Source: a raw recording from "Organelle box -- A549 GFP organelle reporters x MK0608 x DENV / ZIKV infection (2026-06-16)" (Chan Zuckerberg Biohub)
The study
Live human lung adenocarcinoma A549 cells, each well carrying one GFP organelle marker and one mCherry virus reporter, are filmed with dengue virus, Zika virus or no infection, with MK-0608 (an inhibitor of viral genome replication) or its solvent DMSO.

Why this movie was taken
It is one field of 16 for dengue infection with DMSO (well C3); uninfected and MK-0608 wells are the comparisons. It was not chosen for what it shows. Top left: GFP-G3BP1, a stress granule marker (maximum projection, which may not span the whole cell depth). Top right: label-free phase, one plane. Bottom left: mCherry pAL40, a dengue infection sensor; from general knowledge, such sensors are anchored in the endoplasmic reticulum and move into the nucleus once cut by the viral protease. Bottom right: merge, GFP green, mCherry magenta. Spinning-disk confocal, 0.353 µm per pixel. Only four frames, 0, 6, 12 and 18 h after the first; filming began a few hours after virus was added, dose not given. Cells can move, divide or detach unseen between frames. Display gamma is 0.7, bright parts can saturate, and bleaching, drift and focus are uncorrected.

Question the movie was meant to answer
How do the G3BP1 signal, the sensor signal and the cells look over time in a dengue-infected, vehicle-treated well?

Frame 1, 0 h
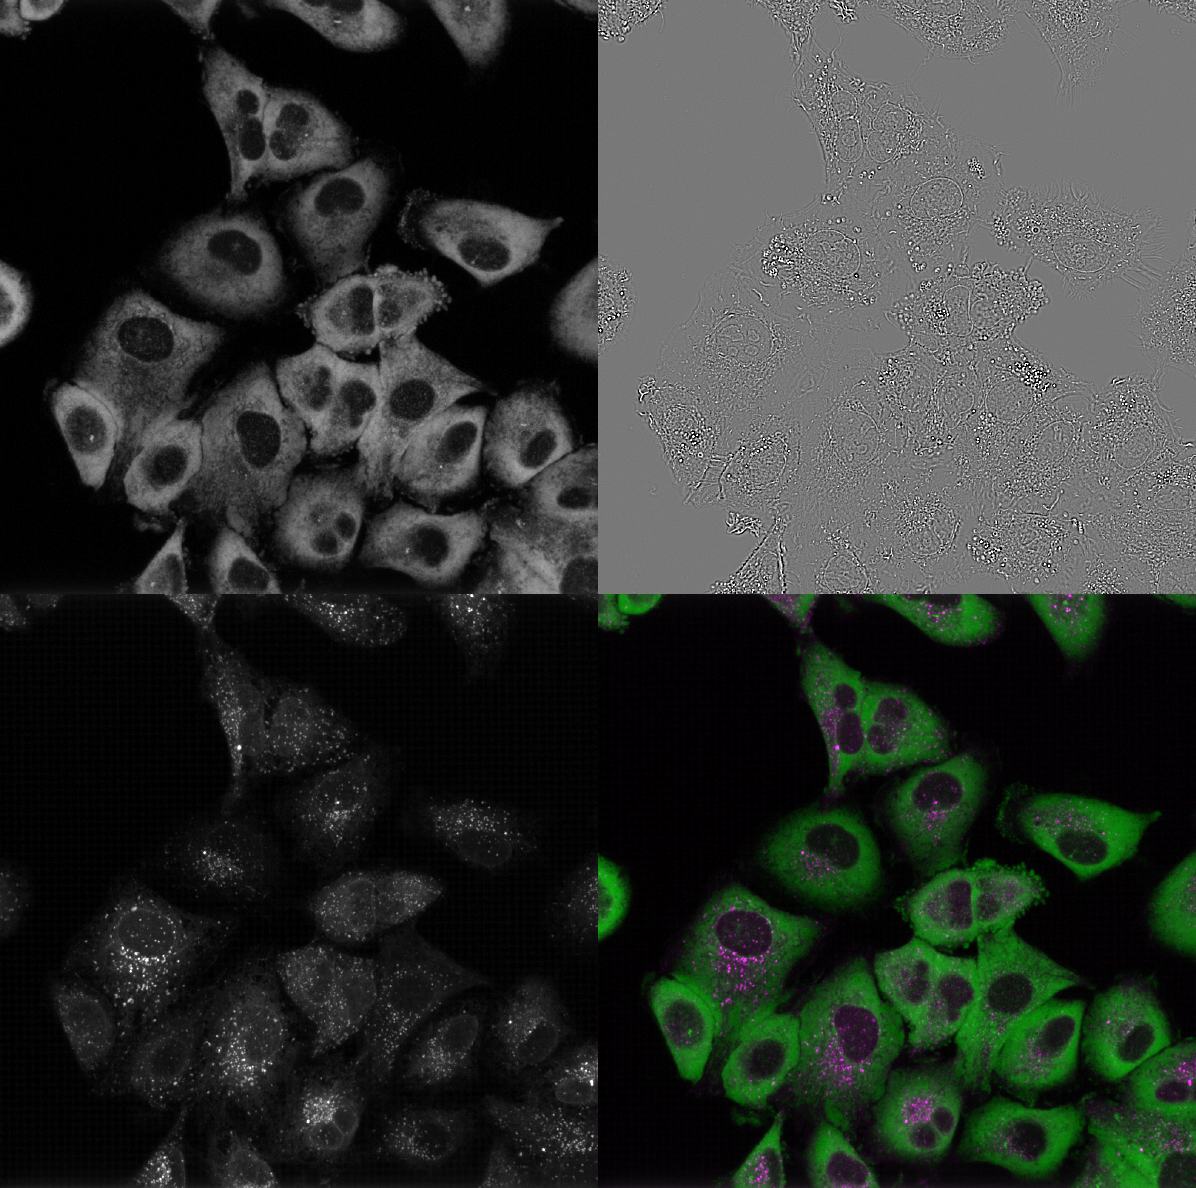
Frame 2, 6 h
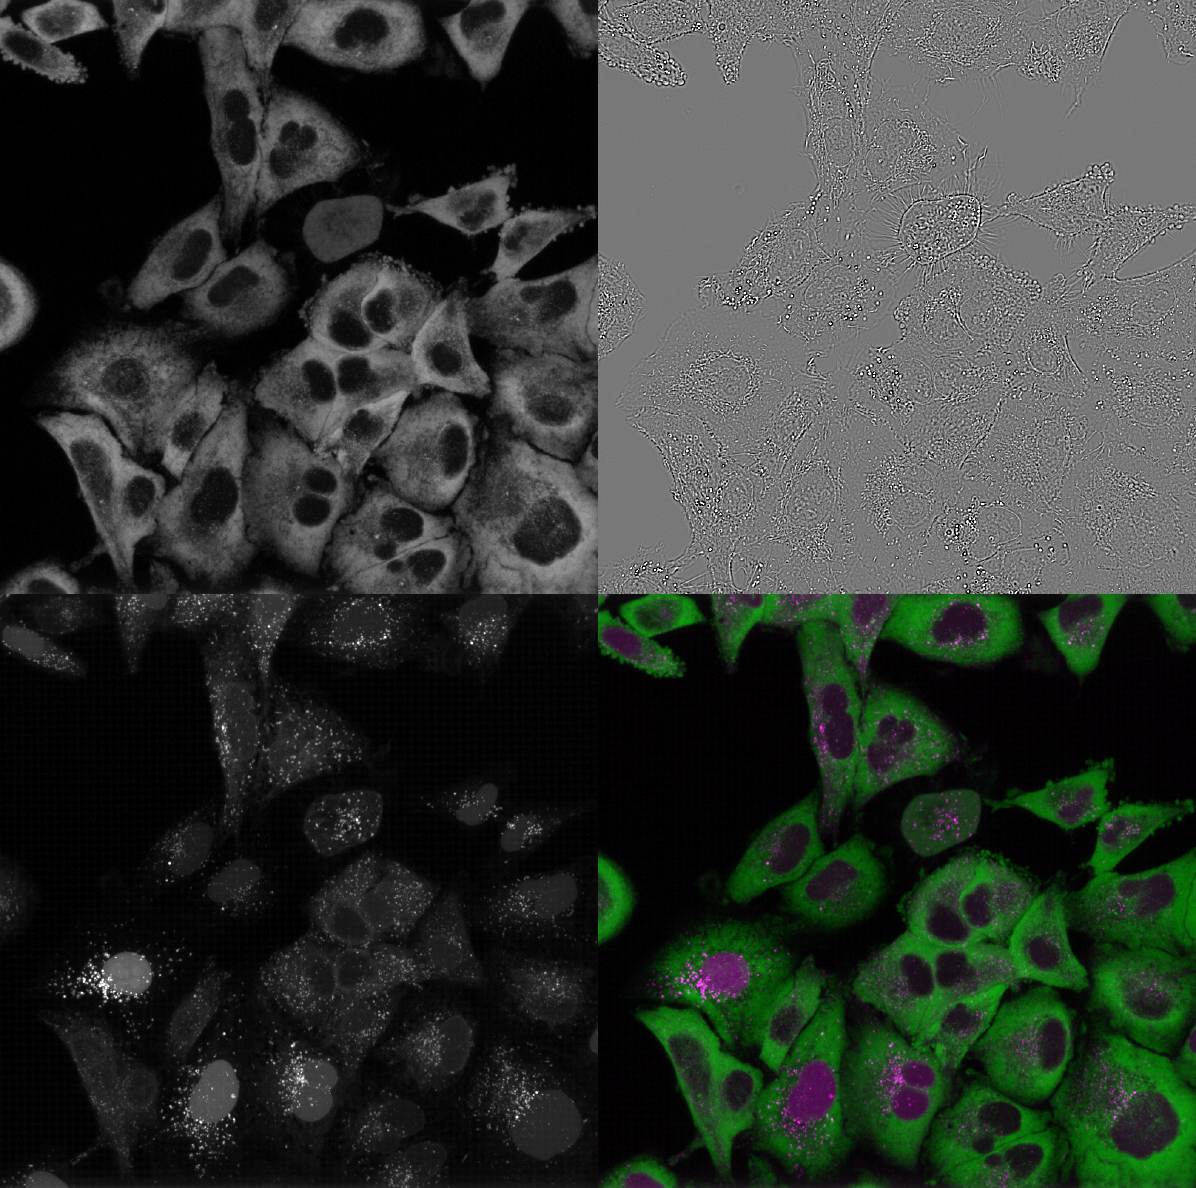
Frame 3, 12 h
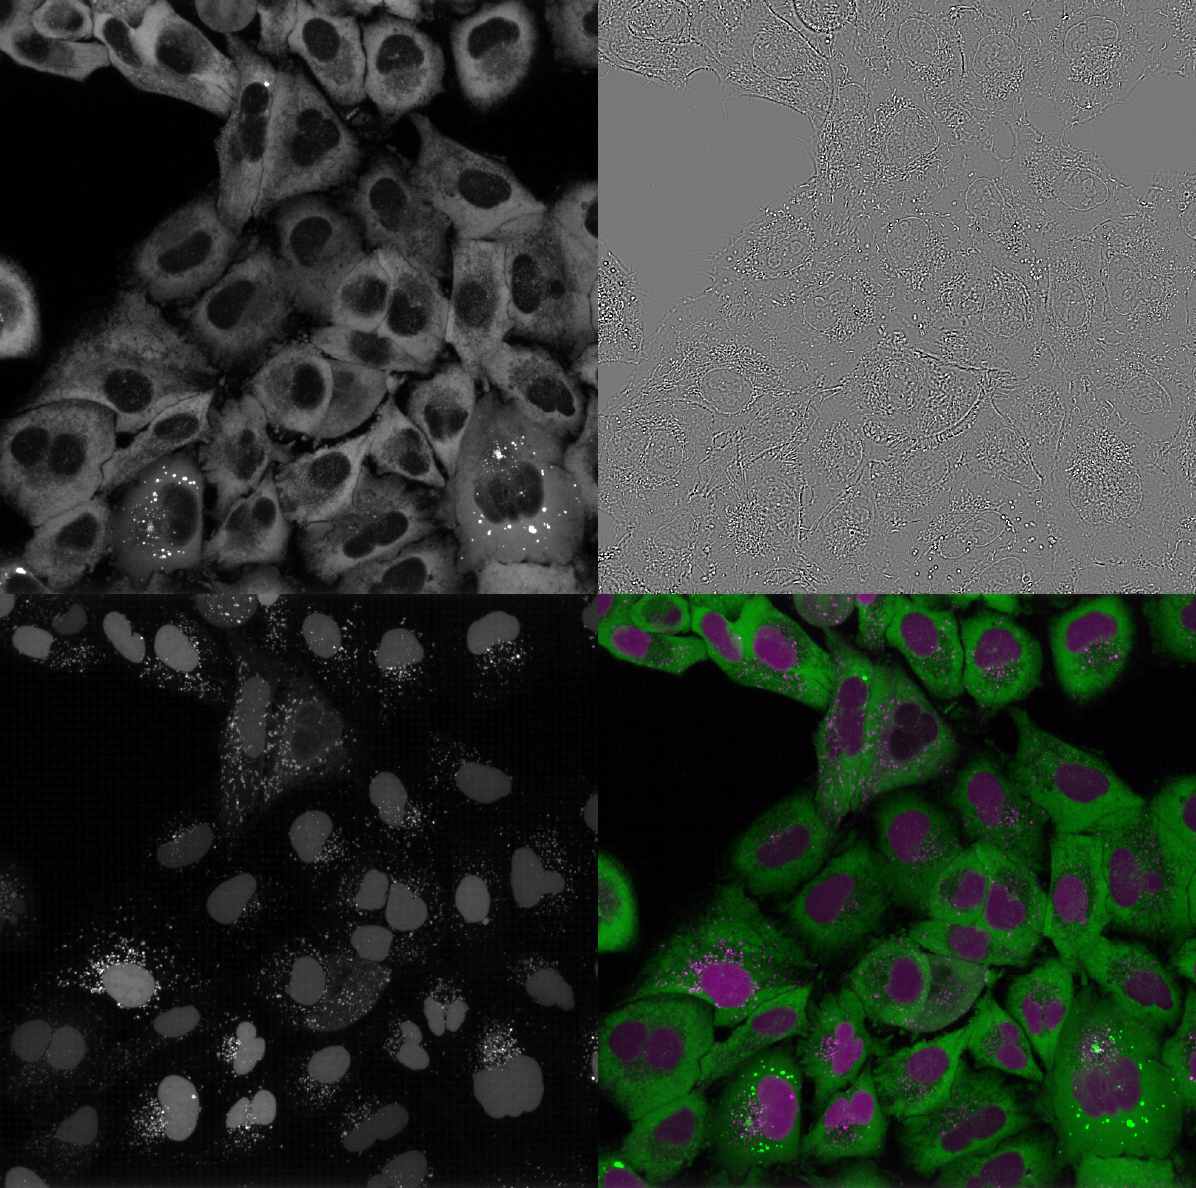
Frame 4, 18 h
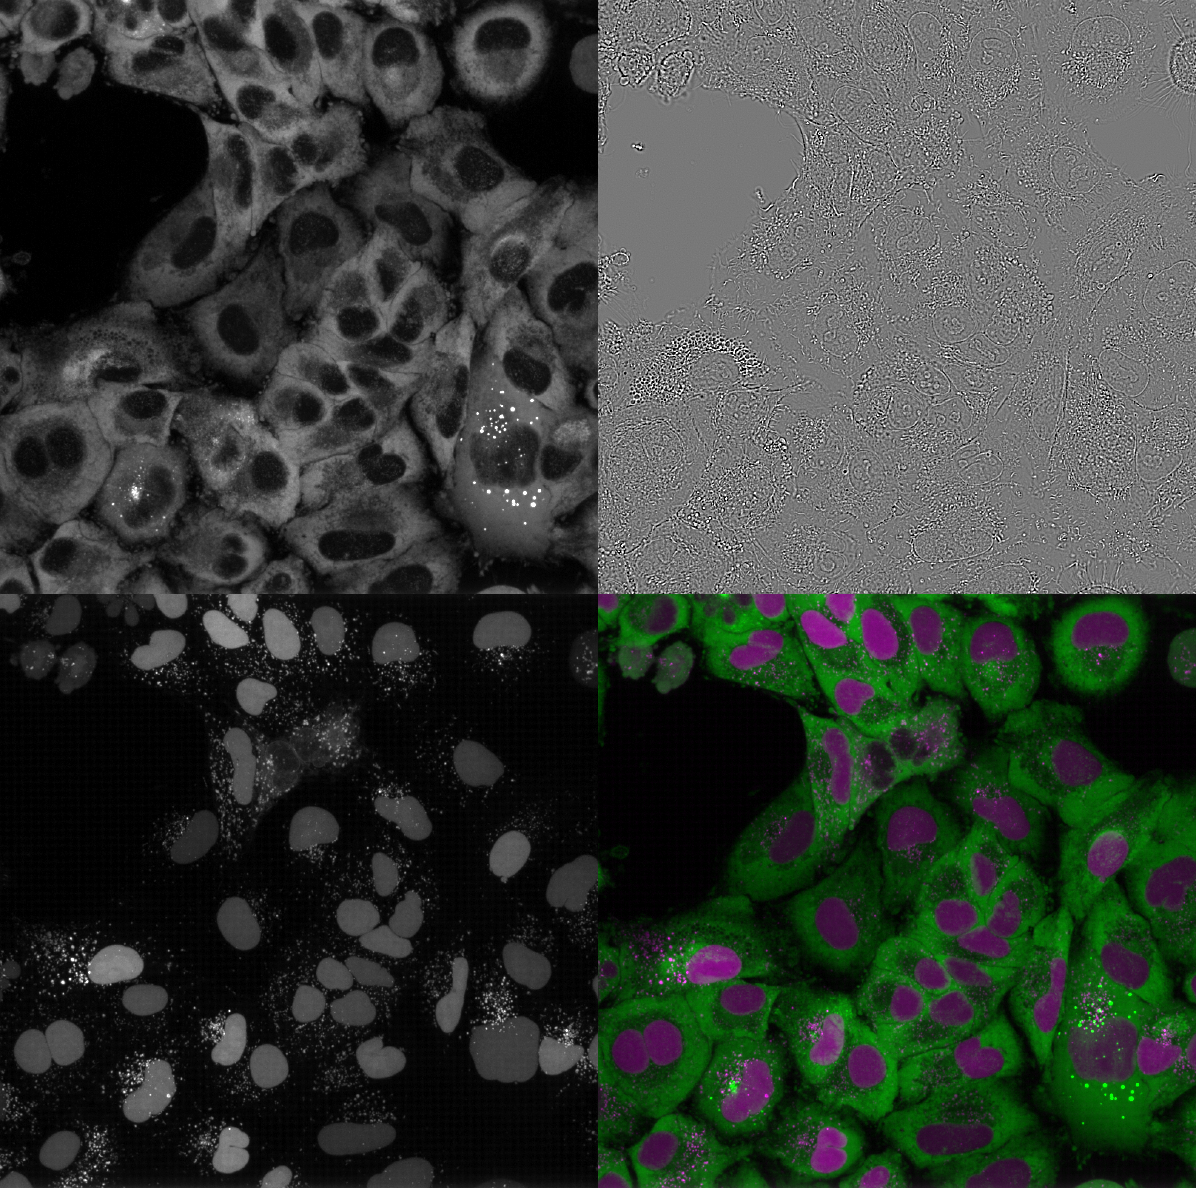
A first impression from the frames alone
G3BP1 granules appear in only a few cells and are uncoupled from sensor strength. At 12 h granules are prominent in one strong early responder and one weak early responder, while the strongest responder has none and most converted cells keep diffuse G3BP1. Protease activity therefore does not predict granules. Flaviviruses often suppress stress granules in other work, so these may be cells where suppression fails or where dsRNA is exposed. The notes report similar granule cells in inhibitor wells without filled nuclei, so the trigger could be incoming virus, a basal stress of this cell line, or something unrelated to replication.

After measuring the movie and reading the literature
Stress-like granules in a few dengue-infected cells
In two fields of a dengue-infected culture, five cells gathered the stress protein G3BP1 into bright granules; all five had switched on the infection sensor, most sensor-positive cells had no granules, and too few cells were seen to prove that the virus is the cause.

What cannot be claimed comes first. Whether these granules are caused by infection is not shown: 5 of 210 infected against 0 of 133 uninfected nuclear objects at 12 h, and 5 of 240 against 0 of 128 at 18 h, give p=0.08 and 0.12, with one well per condition. Stains for granule markers, dsRNA or PKR, and PKR knockout or ISRIB, cannot be run on these data.

The observation itself holds. Two cells of the main field carry compact, very bright G3BP1 granules at 12 and 18 h and none at 0 or 6 h. One is a strong sensor responder (4th of 42), one middling (20th of 42), and the strongest has no compact granules. Most cells with sensor-filled nuclei keep diffuse G3BP1.

The interpretation holds in part. High sensor signal is not sufficient for granules; 'uncoupled' goes too far. All five clear granule cells of the two vehicle-treated infected fields had converted nuclei, with mean field rank 0.82 (p=0.007), but 0.69 (p=0.10) among converted cells only. Nuclear area ranks equally high (0.83, p=0.004), so large cells may simply be more prone to granules or easier to notice. Five hand-picked cells cannot separate these.

Granule cells appeared in 4 of 4 infected fields and 0 of 2 uninfected fields. The reader's inhibitor-well argument needs correction: the striking D_3_3 granule cell has practically no sensor (0.002, equal to background), so its empty nucleus says nothing about infection. In D_3_6 one granule cell has sensor without a clearly filled nucleus; another looks filled, though the automatic value is low. In both MK-0608 infected fields conversion was late rather than absent: 0/54 and 3/56 nuclei above 0.10 at 12 h, 19/53 and 30/64 at 18 h.

Projection and gamma could hide or exaggerate granules but do not explain whole single cells filled with them over two frames; six-hour gaps make the counts minima.

The best inference, about 55%, is granule formation in a minority of infected cells. The nearest paper opened, PMC6613768, reports about 10% of Zika-infected Huh7 cells with granules and under 10% in untreated mock cells, so basal stress remains a live rival. PMC5225315 compared dengue NS5 level with arsenite-induced granules; PMC10653888 shows PKR-dependent eIF2alpha phosphorylation in A549 after 12 h. What is left as new is a small live example pairing G3BP1 with a dengue sensor. The useful next step is blind scoring of all fields, only in sensor-expressing cells and matched for cell size, with granule and dsRNA stains.

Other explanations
1) Basal or other stress unrelated to virus, or a predisposition of large cells: about 25%. For: rarity, large nuclei, non-significant counts, and one D_3_6 cell at 12 h with sensor but no clearly filled nucleus (0.066, rank 0.66). Against: none in the uninfected fields A_3_7 and B_3_3 (0 of 133 and 0 of 128 objects at 12 and 18 h).
2) Incoming virus independent of replication: about 10%. The striking D_3_3 granule cell is not evidence for it: its nucleus reads 0.002 in mCherry, equal to empty background, with almost no sensor even at gain 3, so its infection state is unreadable. The D_3_6 cell at 18 h looks filled by eye and by patch (0.158), but its automatic object reads only 0.071 (rank 0.38; the object is large, so probably merged with surroundings): unresolved. In these fields MK-0608 wells do convert late: nuclei >0.10 are 0/54 and 3/56 at 12 h, 19/53 and 30/64 at 18 h.
3) GFP aggregates, autofluorescence or red bleed-through: about 5%. Against: red puncta are widespread in cells without green granules, and the D_3_3 cell has granules with practically no red signal.
4) Non-canonical G3BP1 bodies (paracrine or RNase L type): about 5%; cannot be separated without markers.
Processing: maximum projection and gamma 0.7 can exaggerate contrast or hide depth, and the projection may miss granules outside its range, so 'no granules' in the strongest responder is a lower bound. They do not explain granules confined to whole single cells over two frames, under the same fixed display in all movies. Six-hour spacing could miss transient granules, so the count of cells ever making them is a minimum.

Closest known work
Nearest: PMC6613768 (opened, passages): about 10% of ZIKV-infected Huh7 cells hold TIA-1 granules, most do not. Same minority pattern; differs in virus, cell line, fixed staining. It also reports under 10% of untreated mock cells with granules, so a basal rate is expected. Its introduction says granules are absent in DENV infection.
PMC5225315 (opened, passages): DENV suppresses arsenite-induced granules in Huh7 and plots NS5 intensity per cell against arsenite-induced granule number; small granule-like foci in ZIKV cells. Closest to 'granules versus infection strength', but arsenite-induced and fixed.
PMC10653888 (opened, passages): in A549, DENV4 and ZIKV raise PKR-dependent p-eIF2alpha after 12 h, peaking at 24 h; passages read show no granule scoring.
PMC9640912 (opened, passages): live DENV protease sensor reaching the nucleus from about 8 h; same principle, no G3BP1.
PMC8976915 and PMC7307175 (abstracts only): bystander granule-like bodies; RNase L-driven granules.
Left as new: only the live pairing of G3BP1 with a dengue sensor in A549, in five cells.

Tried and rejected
Three spot detectors gave false clusters in bright cells and texture, including uninfected ones (A_3_7, 31 spots), so automatic granule frequencies are not quoted; candidates were inspected as crops and the uninfected 12 and 18 h fields at higher contrast, where only bright cells with texture or one or a few small spots appeared. 'D_3_3 shows replication-independence' rejected: no sensor in that cell. Red bleed-through rejected. PMC5533921 not openly available. Sensor and area rank tests are exploratory: five cells chosen by eye, imperfect segmentation, no correction for multiple tests. Uncertain C_3_7 granule sources at edges or in crowded areas were left out.

